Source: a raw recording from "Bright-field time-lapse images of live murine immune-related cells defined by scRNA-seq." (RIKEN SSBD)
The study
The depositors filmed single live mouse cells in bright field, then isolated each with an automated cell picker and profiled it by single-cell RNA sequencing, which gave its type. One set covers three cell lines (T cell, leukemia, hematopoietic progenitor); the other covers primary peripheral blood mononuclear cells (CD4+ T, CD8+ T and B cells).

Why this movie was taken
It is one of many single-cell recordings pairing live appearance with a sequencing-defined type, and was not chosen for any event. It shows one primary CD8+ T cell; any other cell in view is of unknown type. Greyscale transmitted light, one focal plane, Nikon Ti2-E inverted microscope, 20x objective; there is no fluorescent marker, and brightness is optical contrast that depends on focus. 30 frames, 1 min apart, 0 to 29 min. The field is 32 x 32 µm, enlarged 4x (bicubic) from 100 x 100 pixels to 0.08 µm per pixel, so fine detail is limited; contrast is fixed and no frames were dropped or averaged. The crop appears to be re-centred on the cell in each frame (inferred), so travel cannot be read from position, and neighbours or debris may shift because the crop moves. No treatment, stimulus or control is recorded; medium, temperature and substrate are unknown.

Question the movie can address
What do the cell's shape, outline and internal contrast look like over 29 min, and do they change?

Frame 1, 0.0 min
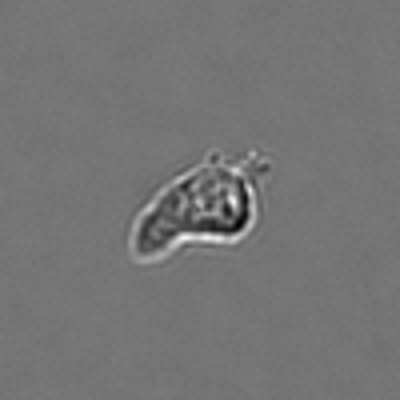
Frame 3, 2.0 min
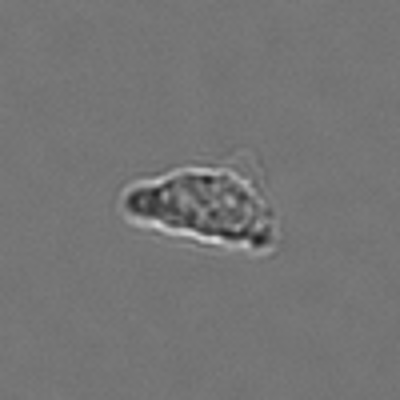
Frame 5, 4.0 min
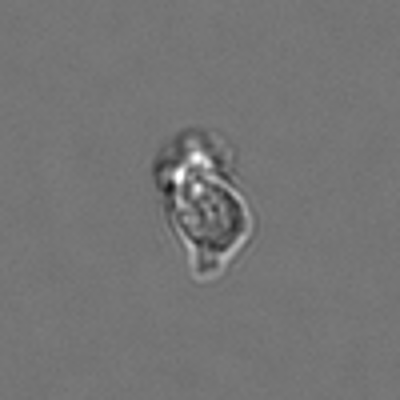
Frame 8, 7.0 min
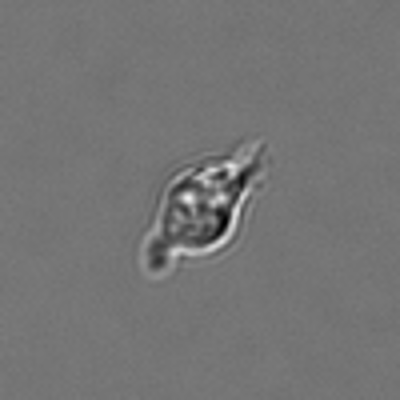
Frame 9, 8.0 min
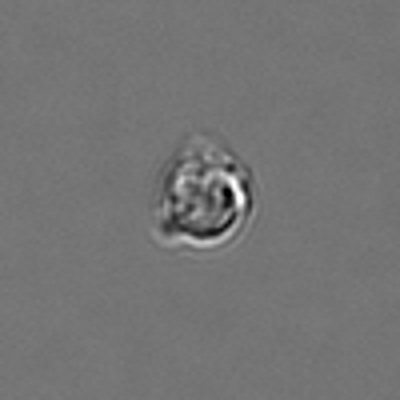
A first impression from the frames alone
A primary CD8+ T cell crawls fast and continuously, with stable polarity, under no recorded stimulus. Seen: the cell is polarized in the first frame and never becomes a featureless sphere. The background texture slides past it every minute; the notes measure about 320 µm of path at a mean of 11 µm/min. A faint background spot gives a separate check: between 18 and 20 min it shifts left, then left and down, by roughly 8-11 µm per minute, opposite to the side on which the tapered rear lies. Known: resting naive lymphocytes in culture are usually round and weakly motile. Inference: this may be an antigen-experienced or recently primed cell, or serum, handling or the substrate may have triggered migration. The paired transcriptome makes this testable.

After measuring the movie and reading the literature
One blood CD8 T cell crawls steadily
One mouse killer-type T cell from blood moved at about 10 micrometres a minute for half an hour, an ordinary T-cell speed, with its tail behind each of the steps that could be scored, but why it moves is not known and other cells in the set may partly be drifting.

The movie shows one primary CD8 T cell that keeps a narrow dark tail and a ragged, changing front for 29 minutes. Its background registers in 29 of 29 frame pairs, far above mismatched frames, and 19 of 19 two-frame gaps close within a pixel. Path: 319 µm, mean 11.0 µm/min, net 178 µm. The first reader's numbers are right.

The test that would settle the matter, the dish's own motion, cannot be run. The texture is shared between movies labelled plates 2, 7 and 4 that were not one simultaneous field, so it probably belongs to the camera or optics. The spot used as a second check is fixed in the same frame. The crop hides neighbours. Cropping and re-centring did not create the motion, because the same method gives 0.5 µm/min for a B cell, but motion against this texture does not exclude flow or stage drift. Drift is a real risk: a round CD4 cell was displaced 97 µm and an often-round CD8 cell 195 µm without a link to shape, and all five displaced cells went right and down on average.

The substitute test is whether movement follows polarity. I shuffled and randomly rotated 90 frames of three movies and marked tails blind. In the main cell the tail lay behind 28 of 28 scorable steps, median angle 13° (p=0.0002), and this survives removal of the mean velocity. Heading and tail turn together in a late near-reversal. Regression gives 9.8 µm/min (8.0-10.6) along the front axis and about 1.7 µm/min constant drift. Against this, the tail fits the step just taken better than the next one (0.95 against 0.77), as trailing would, and an automatic polarity measure agrees only weakly (p=0.015, 8 of 29 reversed). Active crawling remains much the best reading for this cell.

The same claim is not secure for the other CD8 cells. Two of three are polarized and move 10-13 µm/min, but their blind polarity link is weak, about a third of steps oppose it once mean velocity is removed, and most displacement is a constant component that may be drift or straight crawling. CD4 and B controls are one cell each, so no cell-type claim follows.

Biologically this is ordinary. Human naive T cells crawl at 14 µm/min with chemokine on ICAM-1 and swim at 6 µm/min; spontaneously migrating human blood CD8 cells are depleted of naive cells. 'No recorded stimulus' is not 'no stimulus': medium and surface are unknown. Antigen experience is untested and needs the paired transcriptomes and uncropped fields. No source paper was found.

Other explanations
1. Steady drift, sliding or stage motion as main cause in the main movie: 2%. For: all five displaced cells have net motion right and down; a round CD4 cell is displaced 97 µm net; plate2_13 goes 195 µm at straightness 0.95 with no polarity link (cosine -0.11). Against: 0/28 steps opposed to polarity, fitted drift small. In plate2_39 and plate7_3 a constant component of about 7 and 10 µm/min dominates; it could be drift or persistent straight crawling, and the fit cannot separate them.
2. Variable flow dragging a weakly tethered cell whose tail trails: 5%. For: tail fits previous step (0.95) better than next (0.77). Against: ragged changing front, next step still predicted (p=0.0002), flow would have to swing by more than 90° in minutes. Not testable without neighbours.
3. Crop or registration artefact: below 1%. The same method gives 0.5 µm/min for the B cell.
4. Cause of motility: culture, serum, handling or substrate effect about 65%; antigen-experienced or memory-like cell about 25%; other 10%. Guesses; no test available.

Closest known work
PMC10562802 (opened, passages), the nearest. Human naive CD4 T cells: round unstimulated, polarized and moving with CCL21; 14.2 µm/min when adherent on ICAM-1, 6.2 µm/min when swimming, which brackets this cell. S1P-rich serum gave transient polarization only. Differs: human CD4, defined stimulus and surface. What is left as new: only that one mouse blood CD8 cell with a paired transcriptome does this in unrecorded conditions, which is an example and not a finding.
PMC12209751 (opened, passages): human blood CD8 cells that migrate spontaneously in Transwells; naive cells are reduced among them and RNA was compared. Differs: human, bulk, pore migration.
PMC2276041 (abstract only): polarized amoeboid T-cell crawling in 3D matrix.
PMC11520405 (abstract only): immune-cell velocities above 10 µm/min in label-free movies.

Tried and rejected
Background spot as an independent dish reference: fixed in the texture frame and seen in only three crops. Free-particle search for local flow: none usable; spots in plate2_39 are fixed in the texture frame too, and the automatic search missed the known faint spot because of masking, so its negatives do not count. Automatic skewness polarity: picks the wrong end in 8/29 main frames; no significant raw link in plate2_39 (p=0.72), plate7_3 (p=0.14), plate2_13 (p=0.41) or the CD4 cell (p=0.48). Mosaic match of the main movie to the others: none (Z 20.5-23.1, about equal to second peaks). Gap closure failed by more than 1 px in 2/22 in plate2_39. My earlier claim that the other polarized CD8 cells crawl alike was narrowed after the blind test: front-axis speed is 3.5 (1.4-5.2) and 2.5 (-0.4 to 6.9) µm/min.

